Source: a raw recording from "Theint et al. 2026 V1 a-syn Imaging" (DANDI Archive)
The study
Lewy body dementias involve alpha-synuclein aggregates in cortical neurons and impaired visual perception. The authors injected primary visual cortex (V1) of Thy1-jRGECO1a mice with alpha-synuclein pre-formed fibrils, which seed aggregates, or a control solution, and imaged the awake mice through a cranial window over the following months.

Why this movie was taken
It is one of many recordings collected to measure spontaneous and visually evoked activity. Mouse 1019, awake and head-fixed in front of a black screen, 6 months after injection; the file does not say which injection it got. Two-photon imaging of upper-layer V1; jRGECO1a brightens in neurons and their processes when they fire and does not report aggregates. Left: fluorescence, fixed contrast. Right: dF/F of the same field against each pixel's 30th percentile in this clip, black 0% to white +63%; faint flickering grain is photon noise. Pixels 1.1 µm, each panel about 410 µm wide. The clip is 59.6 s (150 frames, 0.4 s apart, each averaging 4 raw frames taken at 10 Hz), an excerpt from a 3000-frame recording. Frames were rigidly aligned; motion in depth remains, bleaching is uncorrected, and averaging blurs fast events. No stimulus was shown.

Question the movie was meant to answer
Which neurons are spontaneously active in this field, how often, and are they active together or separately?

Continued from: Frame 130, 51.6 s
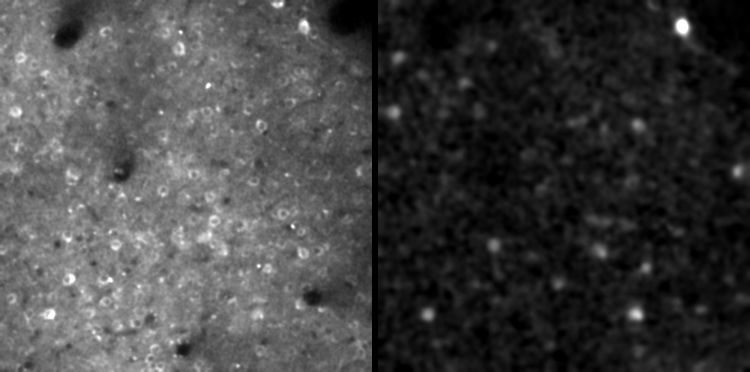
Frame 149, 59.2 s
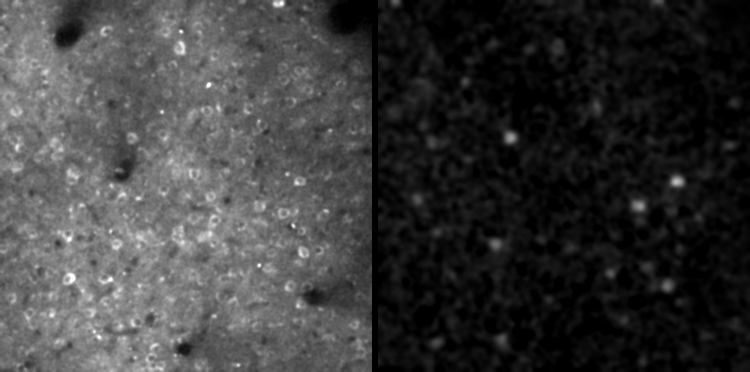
The overlap of 51.6 s strengthens at 52.0 s, when about ten neurons are raised, several near or beyond the top of the scale, and then breaks up into small, changing subsets. The soma near the large corner vessel stays at the top of the scale until 52.8 s and declines slowly through 54.0 and 55.2 s. This is far slower than the sensor's decay, so the cell probably fired for about 2 s and then at a falling rate. At 52.8 s the rings are smeared in raw fluorescence, direct evidence of brain motion, but most of the group stay near baseline once sharpness returns.

At 56.8 s the corner soma is raised again, together with a cell about 50 µm away that exceeds the dF/F scale and fills its ring, so a spike burst is likely. Another soma flares at 57.2 s, a lower-field soma almost alone at 58.0 s, and a soma beside the lower vessel at 58.8 s.

By 59.2 s two somata about 50 µm apart are raised together, one of them already since 58.8 s, so their onsets are staggered. One above the mid-field vessel, raised at 54.0 and 58.4 s, recurs, although its ring is visible mainly at those moments, so focus may contribute. This stretch shows sparse, recurring firing with brief partial overlaps, but not proven connections or any effect of synuclein.

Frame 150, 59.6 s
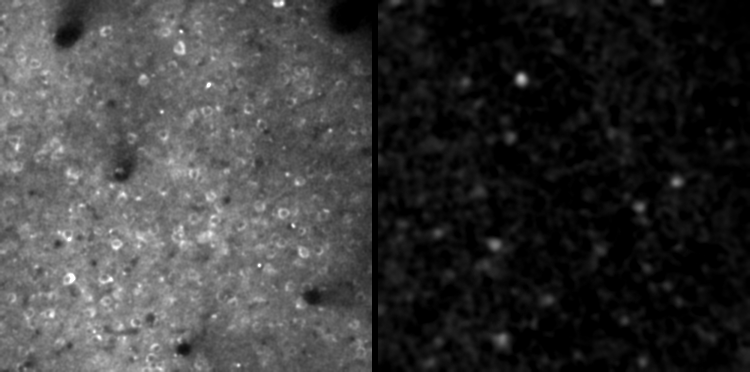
One more neuron fires as the last active subset fades, so the clip ends with the same sparse turnover. A soma in the upper field, between the corner vessel and the mid-field vessel, goes from no clear signal to the strongest response within 0.4 s. It also appears as a compact bright spot in raw fluorescence, where it was barely visible before, so a spike burst is likely, although movement into focus could add to it.

The two somata about 50 µm apart both keep roughly 70% of their signal. The sensor alone would fade faster, so each probably fired a few more spikes after its staggered start. The soma above the mid-field vessel falls to about half, which sensor decay alone can explain; its ring also weakens in raw fluorescence, so focus may contribute too. Two lower-field somata hold or rise slightly despite a slightly darker background, so they probably keep firing. The new cell lights up while the others decline, which is succession rather than synchrony.

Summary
Mostly excitatory neurons in this patch of V1 fire in brief bursts, while a shared background rises and pauses with them. Spikes admit calcium, jRGECO1a brightens, and the soma dims within a few hundred milliseconds once firing stops; in Thy1-jRGECO1a V1 the sensor falls by half in 110 to 180 ms [PMC6181368]. Signals lasting over a second therefore mean repeated firing. Without a visual stimulus, recurrent input and arousal probably drive this.

Until about 33 s, activity passes between scattered cells, typically two or three at a time, with short overlaps such as two somata about 100 µm apart at 24.8 s. Brain movement at 34.4 to 34.8 s is followed by the two largest co-activations, at 35.2 and 36.4 s, the second with neuropil about 13% above baseline. After a quieter stretch, a busier one with much movement runs from about 44 to 53 s. A new cell fires at 59.6 s as others fade.

Near-blackouts at 5.6 to 6.0, 10.0, 11.2, 18.8, 32.0, 38.8 and 41.6 s are probably real lulls: somata and neuropil fall together by 6 to 11% in diffuse signal, while compact, probably calcium-insensitive specks stay bright and focus is unchanged. In a grating recording from the same mouse the diffuse signal follows the 4 s stimulus cycle, so it does report neuropil activity.

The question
The movie answers this largely for one minute. Which: about 140 sites, mostly somata, rose at least 20% above their surroundings at least once. How often: most did so once or twice, a few up to about ten times, such as the corner-vessel soma; movement and focus make these counts approximate, and a minute gives no reliable rates. Together or separately: mostly separately, but not independently. The number of active cells follows the neuropil level, and it falls to none at the deepest lulls. Only 35.2 and 36.4 s exceed the overlap expected if the cells fired independently, and focus may inflate them; those at 24.8, 33.6, 44.0 and 51.6 to 52.0 s do not. The movie cannot show any effect of synuclein.

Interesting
1. Four lower-field somata within about 110 µm recur together over the minute: most pairs are positively correlated (up to about 0.5), although a distant, equally active cell is not correlated with them. The two about 20 µm apart peaked separately at 15.2 to 17.6 s but together at 33.6 s, so fixed local competition is unlikely. Shared input is plausible; confidence is moderate because the cells were picked for being active. Test the pairing in all 3000 raw frames against time-shifted data.

2. A persistently bright soma in the lower field showed no clear transient in the whole clip, although its neighbours did. It may have high resting calcium, excess sensor or poor health; steady firing could also be hidden by the baseline. Its brightness is certain, the cause is not. Image it repeatedly with a calcium-independent marker, then stain for phosphorylated synuclein and cell-stress markers.

3. The lulls occur only before about 42 s, and the later, busier stretch contains much brain movement and none of them. Quiet wakefulness with pauses giving way to an aroused, moving state would fit; in other V1 recordings neuropil fluctuates coherently over at least 200 µm and depends on brain state [PMC5519560]. Confidence is moderate for the lulls and low for the cause. Record running and pupil size alongside a calcium-insensitive fluorophore.

